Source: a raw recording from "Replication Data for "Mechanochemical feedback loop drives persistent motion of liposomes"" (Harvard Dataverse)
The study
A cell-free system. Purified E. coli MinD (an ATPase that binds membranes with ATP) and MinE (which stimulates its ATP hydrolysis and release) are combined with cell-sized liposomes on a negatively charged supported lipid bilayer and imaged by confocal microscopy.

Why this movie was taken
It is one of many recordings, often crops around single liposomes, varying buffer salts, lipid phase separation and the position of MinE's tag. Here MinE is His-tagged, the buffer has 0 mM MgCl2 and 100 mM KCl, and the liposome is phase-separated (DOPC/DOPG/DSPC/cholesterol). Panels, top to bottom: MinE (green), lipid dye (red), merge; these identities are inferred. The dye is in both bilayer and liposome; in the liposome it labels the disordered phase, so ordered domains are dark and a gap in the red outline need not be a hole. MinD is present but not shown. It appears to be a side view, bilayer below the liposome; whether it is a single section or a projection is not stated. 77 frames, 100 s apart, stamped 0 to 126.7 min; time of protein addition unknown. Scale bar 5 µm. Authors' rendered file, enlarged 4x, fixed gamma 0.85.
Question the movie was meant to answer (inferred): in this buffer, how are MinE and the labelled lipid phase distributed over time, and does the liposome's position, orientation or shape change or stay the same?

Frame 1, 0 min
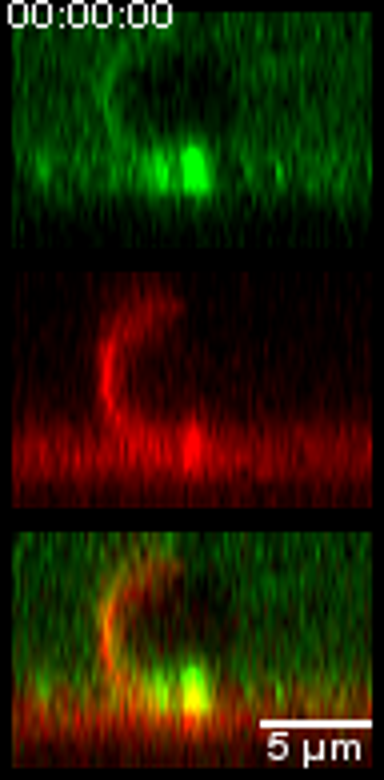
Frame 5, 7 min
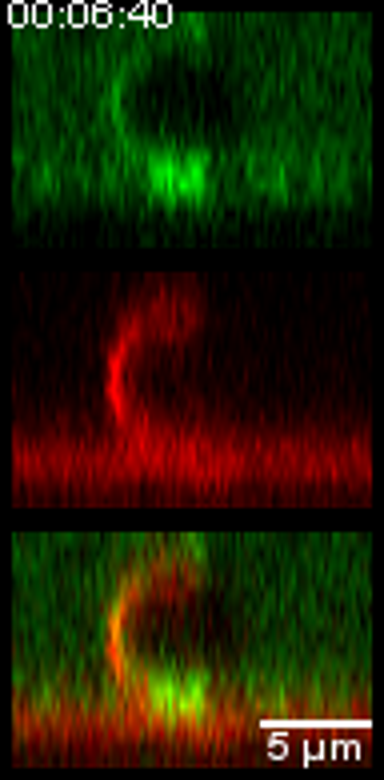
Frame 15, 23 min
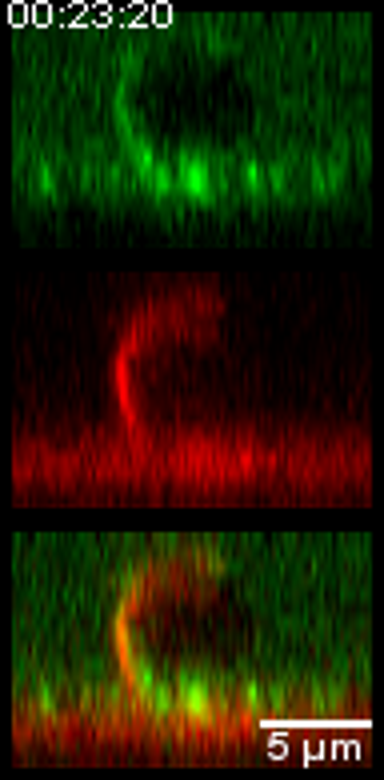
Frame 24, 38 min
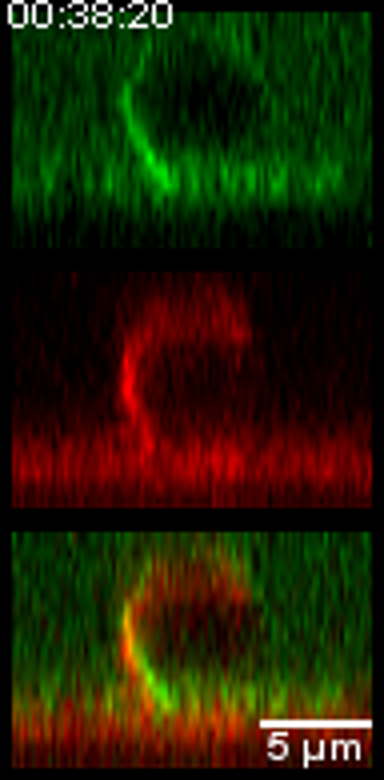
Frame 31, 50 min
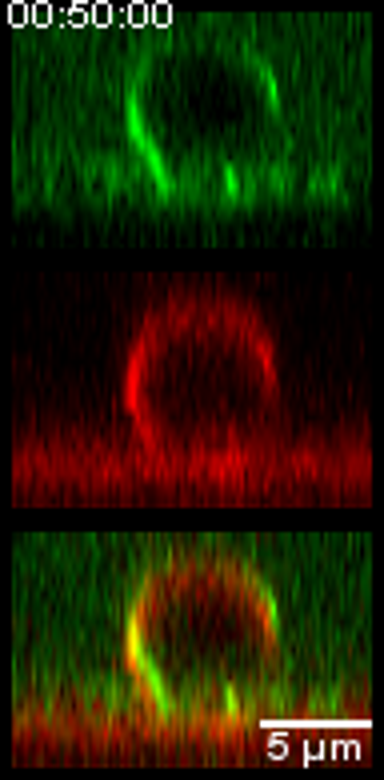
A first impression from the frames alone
Large net turn of the liposome, almost in place, at a rate that hindered thermal rotation may also explain. Frames: the disordered phase moves from the original flank (0 min) to a cap (about 63-80 min) and then to the opposite flank (100 min), about 130 degrees at the leading edge. The liposome slides only about 1 µm, nearly all before 45 min. Rolling without slip would need about 7 µm, so it slips or pivots. Established knowledge: a free sphere of about 3 µm radius in water has a rotational diffusion coefficient near 0.006 rad²/s, or about 1 rad per axis in 100 s. Inference: the liposome is far from free. The late rocking of 10-20 degrees over a few minutes implies a roughly 20-40-fold smaller coefficient, and a random walk with that value could reach about 80 degrees r.m.s. in 100 min. The turn is therefore striking, but one trajectory does not require an active drive. The useful questions are what brakes the rotation and whether turns share a direction across liposomes.

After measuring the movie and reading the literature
Two-phase liposome slowly turns almost in place
In one side view, the edge of a liposome's dyed phase swung about 126 degrees in 100 minutes and then partly back while the liposome moved only about 1 micrometre, but this view cannot tell tilting from turning about the vertical or from flow of the lipid phase, and the cause was not tested.

The tests that would decide the meaning of this turn cannot be run here: no 3D orientation, no material mark on the membrane, no movie without ATP or Min. What follows is one liposome in one rendered side view.

The dyed, disordered phase serves as an orientation mark. After subtracting bilayer haze, its leading edge goes from +76 degrees through +40 and -24 to -50, 126 degrees in 100 min. The other edge, measurable in 36 of 77 frames, follows from 224 to 144 degrees. The lumen moves 0.8 um, or 1.4 um by rim fit, against 6.6 um for rolling without slip. Stage drift is at most one pixel and no frames repeat. The observation is confirmed; the reader's range stops before a return swing of about 26 degrees.

Could the view produce it? The movement is not an averaging or drift artefact, but the angle depends on the view. The dark interior suggests a thin section, and a tilted domain turning about the vertical would also appear to cross from left to right in it. Such a model fits the two-edge frames as well as tilt (rms 5.2 against 5.8 degrees), though its best fit misses the early angle. The arc also shrinks by 20-34 degrees, so reshaping or flow of the phase remains possible. The authors' crop was chosen, and time before it is unknown.

Of five other movies opened, one shows large reorientation with little travel: 3841-1, from above, where the domain swings over 100 degrees in both directions, sometimes within three frames. In Extended-Data-Fig-6 the gap changes direction while the liposome travels beside a neighbour. Fig-5 travels with its gap at the rear early on. The other two give no support.

Is a drive needed? The step statistics give about 8e-5 rad2/s, some 80 times slower than a free 3 um sphere, not 20-40 times. A memoryless walk at that rate gives 55 degrees r.m.s. and reaches 130 degrees in 1.7% of simulations; with the one-frame variance, 0.09%. The mean step differs nominally from zero (t about 3.3). These count against a plain thermal walk. For it are the reversal and the two-way swings in 3841-1; the lag exponent, 1.42, does not discriminate. One selected track cannot settle this. MinE on the rim changes side with the dyed phase, while its contact changes from one patch to two feet and then stays nearly fixed; this shows association, not torque.

Seen: a large, partly reversing orientation change with little travel. Inferred: braked, slipping body rotation. Untested: axis and cause. The nearest opened paper, PMC12931262, treats rotation against slip in magnetically driven vesicles. The source article was not readable; its record does not mention rotation.

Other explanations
1. Turn about the vertical of a tilted domain, so a fixed section sees left become right: about 35% as main component (a form of body rotation, so it overlaps with the above). For: 3841-1 turns in azimuth; arc wider midway; fixed-tilt model fits the 36 two-edge frames as well as pure tilt (rms 5.2 v 5.8 deg, one more parameter). Against: its best fit allows a right edge of at most +38 deg, +76 is seen early; other near-equal fits were not checked for this.
2. Domain flow or reshaping on a membrane that does not turn: about 25-40%. For: phase edges are not material marks; arc changes by 20-34 deg; fast flips in 3841-1. Against: roughly conserved arc. Untested.
3. Drive by Min asymmetry: about 20%. For: nominal drift (t about 3.3) and rare net turn in simulations. Against: reversal, two-way swings in 3841-1; MinE follows the dyed phase, so its side switch can be a consequence; no control.
4. Convection, an unseen neighbour or relaxation of the contact (one MinE patch becoming two, with the initial slide): about 20%, not testable.
5. Stage drift, bleaching, repeated frames: excluded as main cause.
Axis and cause are separate questions, so shares overlap.

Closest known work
Nearest opened: PMC12931262 (passages): vesicles driven by a rotating internal magnetic particle; solid-like membranes rotate as rigid bodies, fluid ones flow and slip. Same: rotation v slip of a vesicle on a surface. Differs: external drive, no Min.
PMC7986748 (passages): MinDE deform and spread flat vesicles on a bilayer; cites tank-tread spreading; salt alters adhesion. Same proteins; no turning round vesicle in passages read.
PMC12378535 (opened, word search found no rotation or rolling passage): adhesion of vesicles to bilayers.
PMC6823393 (abstract only): Min proteins deform liposomes from inside.
Source paper: not opened. Hindered rotational diffusion near a surface is textbook knowledge.
Left as new: one described large orientation swing with little travel in this system, not a mechanism; it may be in the unread paper.

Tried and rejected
Matching the side view to a line of 3841-1: best r 0.68 only at a minimum-overlap edge position, not accepted. Edge finder without bilayer subtraction failed after frame 28. Two-level step fit jumped 60-80 deg at frames 34-46, replaced by a threshold with the hidden edge censored. Side views in Fig-5, Extended-Data-Fig-6 and 3739-4 are maximum projections and cannot give tilt. Offset direction in Fig-5 (about 1 px) was not used; in Extended-Data-Fig-6 the segment includes an attached neighbour, so its angles are only indicative; my first draft counted it as a repeat, now withdrawn.

